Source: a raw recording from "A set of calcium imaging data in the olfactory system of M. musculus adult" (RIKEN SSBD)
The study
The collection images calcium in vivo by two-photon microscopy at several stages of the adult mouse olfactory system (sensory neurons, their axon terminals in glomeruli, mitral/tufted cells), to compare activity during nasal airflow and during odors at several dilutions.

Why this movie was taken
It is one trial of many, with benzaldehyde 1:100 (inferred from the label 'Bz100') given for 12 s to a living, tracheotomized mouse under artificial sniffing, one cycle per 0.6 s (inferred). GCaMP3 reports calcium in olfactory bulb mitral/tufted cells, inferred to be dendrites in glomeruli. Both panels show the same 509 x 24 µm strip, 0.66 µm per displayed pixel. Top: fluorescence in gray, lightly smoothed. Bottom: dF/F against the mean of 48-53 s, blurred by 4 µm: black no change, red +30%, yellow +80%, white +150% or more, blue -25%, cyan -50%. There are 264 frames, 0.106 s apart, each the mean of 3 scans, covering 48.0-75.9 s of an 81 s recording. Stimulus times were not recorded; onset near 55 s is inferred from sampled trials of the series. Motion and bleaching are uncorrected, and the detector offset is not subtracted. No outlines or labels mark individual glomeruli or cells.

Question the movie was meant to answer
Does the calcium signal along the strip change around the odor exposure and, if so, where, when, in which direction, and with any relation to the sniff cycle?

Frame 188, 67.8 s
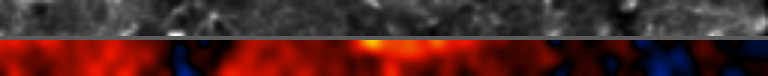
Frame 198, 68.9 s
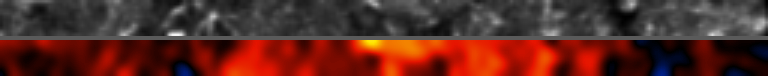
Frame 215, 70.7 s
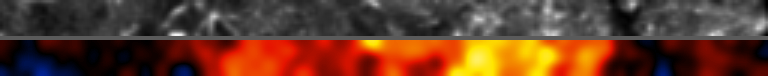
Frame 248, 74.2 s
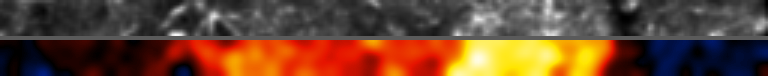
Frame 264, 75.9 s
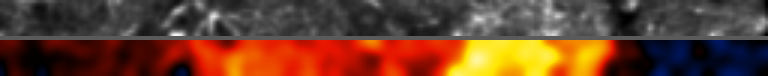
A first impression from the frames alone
Rebound pulses arrive nearly half a sniff later than odor pulses. Seen: rebound peaks at about 69.0, 69.5, 70.2 and 70.7 s fall between the airflow peaks of the far end and wedge, whereas during odor this territory peaked slightly before the far end. The notes measure a shift of nearly 0.3 s, held to the end and present in three repeats. Inference: the drive may arrive on the opposite airflow stroke (odor desorbing from mucosa or tubing on exhalation), be weak and therefore late, or be delayed by inhibition. A near half-cycle jump that then holds steady fits a stroke switch better than gradual weakening of drive, since the phase did not shift progressively while the odor response ran down.

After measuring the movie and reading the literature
After-odor activity beats opposite to the odor response
In four of four repeats from one view of a mouse's smell centre, a patch that pulsed with each artificial sniff during an odor fell almost silent when the odor ended, then became active again with pulses about half a sniff out of step, for reasons not yet known.

What cannot be tested comes first: there is no airflow trace, sensory-axon recording, second sniff period, weaker odor or other field here, so the cause stays open. The count is four trials of one field.

During benzaldehyde every territory of the strip pulsed at the artificial sniff rate. The most strongly driven one ran down over 12 s, fell close to baseline near 68 s, then climbed again for 4-5 s with new pulses. With one fixed period per recording, the left territory serves as a clock: its airflow phase after odor matches that before within 0.02 cycle. Against it, the strong territory peaked at 0.94-0.96 early in odor, 0.99-0.02 late in odor and 0.41-0.45 in the rebound. Counted sniff by sniff, 0 of 52 odor cycles and 44 of 44 rebound cycles were late; the neighbouring wedge gave the same numbers, and left gave 0 of 44.

Processing did not make this. Pulses of unchanged phase, simulated on the same baseline with three-scan averaging, came back unchanged. Excluding near-saturated pixels changed nothing and lateral motion is tiny. Depth motion was not measured; a bright structure modulated at constant phase shows how a shared motion or cell signal would look, and it does not reverse.

Several results went against the first reading or mine. The wedge reverses as well. The far end is late after odor (41/44) and leaned late before it (28/40), so it is no in-phase reference. Phase drifts in odor and again by 0.02-0.08 within the rebound. Left's rhythm is weaker after odor, equivalent to a small counter-phase addition, so the change may not be strictly local. The modulation image fits mean brightness almost as well as the rebound increment.

Weak drive alone is unlikely: before odor the wedge followed airflow with similar relative amplitude at the opposite phase, and reported adaptation delays are 15-24 ms. The first reader's stroke switch remains possible, but left and far answered the odor without a lasting rise. Airflow-locked inhibition would give a sign reversal, and respiration does gate mitral/tufted output; yet early rebound pulses are deep, and suppression in these cells often mirrors their input. Recovery of blocked sensory neurons is a third option.

Post-odor activity as such is known. What I did not find in print is reversal of sniff phase in the same territory; the likely source paper could not be opened. Cell type, odor timing and sniff period are inferred in the record.

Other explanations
1. Sniff generator changed phase: rejected (<2%); left returns to pre-odor phase within 0.02 cycle in 4/4, 0/44 late cycles.
2. Weak drive is simply late: unlikely (about 8%). Wedge before odor had 4.0-6.8% modulation against 3.7-4.1% in rebound, but peaked at 0.93-0.95 rather than 0.38-0.44, 0/40 against 44/44 late cycles. This compares airflow drive; weak odor drive was not tested. Adaptation delays sharp responses in awake mice by about 15-24 ms, against 250-270 ms here.
3. Averaging, detrending, saturation, lateral motion: <3%.
4. Z motion or a common brightness change: about 4%, not measured directly. Against my reading: modulation correlates with mean brightness (0.88-0.91) nearly as well as with the rebound increment (0.91-0.94), and a bright structure at x 165-190 is modulated 5-9% throughout, either a cell or motion. But that structure keeps phase 0.01-0.12 (0/44 late), and strong was modulated only 2-3% before odor, so shared motion would not give a 7% reversed signal.
5. Light or neuropil from a late-phase neighbour such as the far end: about 5%. Far amplitude after odor (7-11) is below that of strong (22-25), and dark gaps do not share it.
6. Indicator kinetics: a fixed linear filter cannot reverse phase; nonlinear effects should be below a quarter cycle (inference).
7. Fixed delay versus fixed phase: not separable at one sniff period.
8. Opposite stroke, inhibition, sensory-neuron recovery: all alive.

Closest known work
Nearest for the post-odor part: PMC13066794 (opened by keyword): mouse bulb and locust OFF responses, anticorrelated with ON responses and lasting seconds. Same: long post-odor activity. Differs: largely other ensembles; no hit for breath or respiratory cycle. Left as new: the same territory answers during and after odor at opposite sniff phases.
Nearest for mechanism: PMC5179112 (opened by keyword): respiration-linked activity gates sensory-evoked firing to periods outside the respiratory burst, with inhibition modelled. Differs: optogenetic input, no odor rebound.
PMC4672005 (opened by keyword): adaptation delays sharp responses by 15-24 ms and threefold dilution by 7.5-9.4 ms; no half-cycle reversal in passages read.
PMC8059884 (opened by keyword): MT suppression usually mirrored in glutamate input, which favors a presynaptic cause and speaks against my (a); no phase reversal in passages.
PMC6397952: cells selective for concentration decrements. PMC3610170: MT glomerular calcium follows sniffs. PMC3027679: flow rate reshapes MT activity. PMC6597857: inhalation-linked latencies. All opened by keyword; no matching phase reversal in passages.
PMC4208450, PMC3626767 (abstracts only): retronasal responses differ from orthonasal; feasibility of the stroke account only.
Patterson et al. 2013 PNAS odor afterimage: reference seen in a check, not opened.

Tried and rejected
Generator phase change. Averaging or detrending artefact, by fixed-phase surrogate. Saturated pixels. Lateral motion. Repeated frames. Pulse shape as a test of peaks versus dips: rise fraction 0.38-0.50, skew small, not decisive. Reversal in every rising territory: rejected, mid rises by about 56-101 with little net rhythm and no consistent phase. Far end as clock: rejected, its own phase depends on odor.

